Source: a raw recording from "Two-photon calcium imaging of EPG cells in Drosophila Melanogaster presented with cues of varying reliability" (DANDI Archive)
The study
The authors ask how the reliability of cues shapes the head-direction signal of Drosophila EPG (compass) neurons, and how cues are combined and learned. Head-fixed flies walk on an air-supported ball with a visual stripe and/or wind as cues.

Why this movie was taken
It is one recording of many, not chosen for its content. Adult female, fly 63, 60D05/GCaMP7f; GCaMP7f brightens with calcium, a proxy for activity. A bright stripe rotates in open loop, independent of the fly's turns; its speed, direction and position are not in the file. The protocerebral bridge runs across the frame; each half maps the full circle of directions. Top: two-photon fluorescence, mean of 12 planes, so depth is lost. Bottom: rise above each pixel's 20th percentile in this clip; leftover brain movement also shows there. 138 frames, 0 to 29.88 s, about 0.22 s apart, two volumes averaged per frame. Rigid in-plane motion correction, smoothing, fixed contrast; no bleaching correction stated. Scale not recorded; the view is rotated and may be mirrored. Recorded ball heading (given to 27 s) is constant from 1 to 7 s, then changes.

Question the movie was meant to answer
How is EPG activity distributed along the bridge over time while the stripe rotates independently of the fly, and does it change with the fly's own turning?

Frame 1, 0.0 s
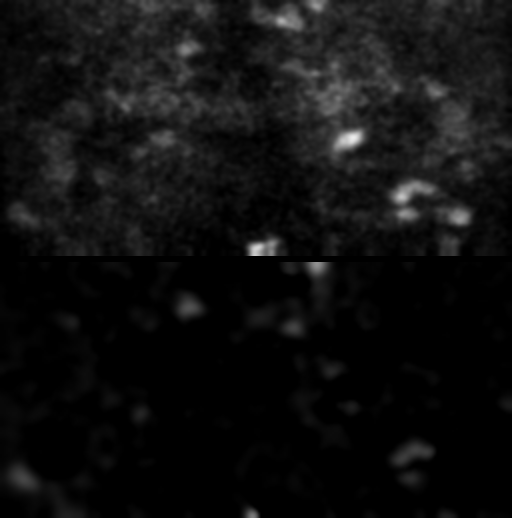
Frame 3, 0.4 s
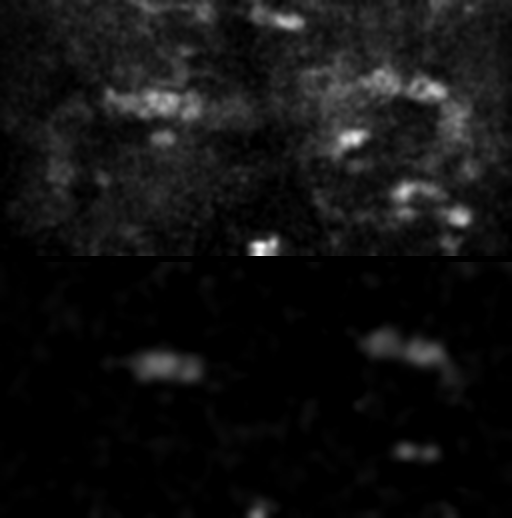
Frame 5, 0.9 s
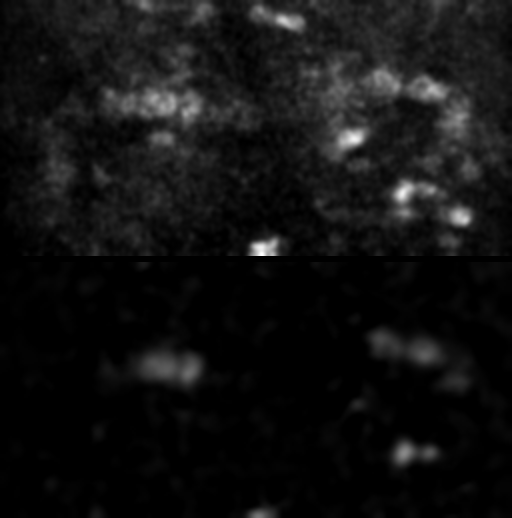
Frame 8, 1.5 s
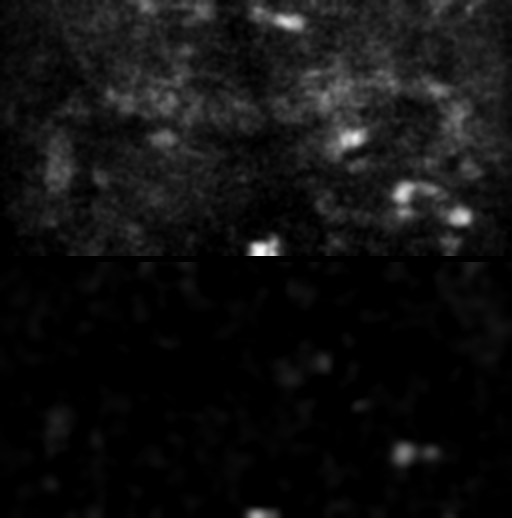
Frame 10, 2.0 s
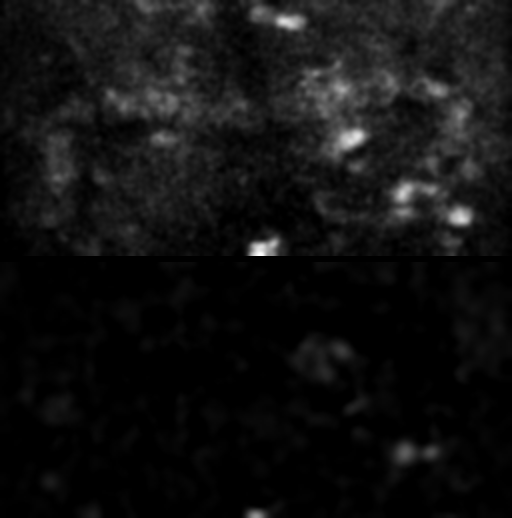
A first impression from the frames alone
The compass bump gains amplitude abruptly at about 8 s while its roughly 1.9 s rhythm carries through almost in phase. Seen: in the kymograph, mid-half activity is centred near 0.8, 2.6, 4.4 and 6.4 s while weak, then near 8.5, 10.3, 12.1 and 14.1 s while strong. Extending the later rhythm backwards predicts the faint early peaks to within about one frame. Amplitude more than doubles within one cycle. Given: ball heading is constant from 1 to 7 s and changes afterwards. Inference: a timing signal, probably the rotating stripe, drives the ring throughout, and a separate gain, probably locomotion or arousal, sets how strongly EPG neurons respond. Phase continuity is stronger evidence than an equal period, because a bump restarted from within the network could begin at any phase. In other work bump amplitude grows with rotational speed (PMC9729112).

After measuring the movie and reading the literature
Fly compass follows stripe weakly until fly moves
In three recordings of one fly, the brain's compass signal pulsed faintly at a steady rate, probably following a circling stripe, then grew about two- to fourfold within a cycle or two at nearly unchanged timing, around when the ball record changed.

Not tested, because the data are missing: stripe position, forward walking, and open-loop trials in darkness or with a still stripe. The cause of the rhythm and of the jump is therefore inferred.

The fly's compass neurons hold a patch of activity that marks direction. The first reader saw a faint regular sweep along the bridge that became strong near 8 s without losing its beat. The pixels confirm it. Fitted separately, the early period is 1.890 s and the late one 1.904 s; running the late rhythm backwards misses the early peaks by 12 degrees, a third of a frame. Cycle amplitude goes from 0.35-0.18 to 0.66 and 1.00. Averaging, motion and detector gain do not explain it.

The weak-to-strong jump appears in 4 of 5 open-loop movies from two flies; the fifth is strong from the start. Clear phase continuity is narrower: 3 of 3 movies of fly 63. In fly 30 the early activity mostly rocks around two middle patches, one region is off by 56 degrees and another measure is weak.

The clock is probably the stripe: 4 of 4 movies with a weak epoch share a period to within 0.004 s, and three trials of one fly share nearly the same phase from file start. Yet 189 deg/s matches neither of the nearest listed speeds, 180 and 200.

A change of state probably sets the strength. In 3 of 3 jump movies with believable ball data the jump comes near the first turning, and in one closed-loop fly brightness follows heading change in darkness and with a stripe (rho 0.76 and 0.71). Against a speed-graded gain, amplitude in the strong epoch is unrelated to turning in 4 of 4 movies and stays full in 11 of 11 seconds with almost no net turn. In movie 049 the weak epoch carries an implausible ball reading. Against a single gain, regions scale unequally and troughs and cell bodies brighten.

The faint bump leads by 12-14 degrees in all three fly-63 movies, more than the late scatter of 3-6 degrees. A toy indicator model gave 1 degree at most, so this small step is unexplained.

The source paper's Methods place open-loop rotation in Extended Data Fig. 7, which I could not see, and exclude immobile moments from accuracy. The nearest paper, PMC9729112, already links bump amplitude to turning and dopamine, and used rotating cues in flies not on a treadmill. What I did not find in print is near phase continuity across the transition at this cue speed, and that rests on one fly.

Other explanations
1. Added excitation, threshold or supralinear GCaMP7f, not a multiplicative gain: about 45% as a contributor. For: troughs and somata brighten, the weakest regions grow most. In a toy indicator model a baseline shift alone gave only 1.4x modulation, against 2.4-4.5x for larger drive; one parameter set, so weak evidence against.
2. Stripe began to rotate or brightened near 8 s: about 5%. Against: same period from 0.3 s; jump time differs by trial (about 8, 11, 5, 9.5 s). Not testable directly.
3. Trial-start adaptation: about 7%. For: the first main-movie cycles decline, 0.35 to 0.18. Against: variable jump times, none in fly 64, brightness dips mid-recording in closed loop.
4. Brain movement, focus, detector gain or processing: about 2%.
5. Self-generated ring rhythm: about 3%. Against: period shared between two flies, shared phase from trial start in one.
6. Real phase step at onset. Pooled early lead 12, 14, 13 deg in 3 of 3 fly-63 movies, 4 deg in fly 30, against late cycle scatter of 3-7 deg. A toy indicator with linear decay and Hill saturation gave at most 1 deg, so it does not explain the step; amplitude-dependent kinetics or network inertia were not tested.

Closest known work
PMC9729112 (opened) is nearest. Same: EPG bump amplitude correlates with rotational speed, "confirming the findings of previous reports", almost lost when ExR2 dopamine neurons are hyperpolarised; ExR2 activation transiently raises bump and single-cell response amplitude; Figs. 2-3 used flies not standing on a treadmill, with a rotating cue (open-loop bar about 18 deg/s). So following without walking, and a variable response strength, are known. Left as new: near phase continuity across a spontaneous weak-to-strong transition at about 189 deg/s, clear in three movies of one fly.
PMC5440168 (opened). Same: EPG bump amplitude, not half-width, varies with angular velocity. Differs: no open-loop rest-to-movement comparison in passages read.
PMC12724720 (opened). Octopamine and head-direction plasticity; no such transition in passages read.
PMC4704792 could not be opened. Searches returned no match, but cover only titles and abstracts in open PMC.

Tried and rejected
A frame-by-frame phasor decoder failed in the main movie (false late period 2.11 s, early lead misread as 160 deg) because of unwrapping slips on an elliptical orbit; regional harmonic regression and a per-cycle projection agree with each other and replaced it. Its fly-64 slope (4.46 s) was dropped for the spectral period, 3.885 s. Dropped from my first version: indicator kinetics as an easy account of the phase lead (toy model), and "repeats in 3 of 4" as a count for phase continuity. The -1300 deg/s ball reading in 049 is not taken as turning. Not possible: stripe log, forward speed, raw volumes.

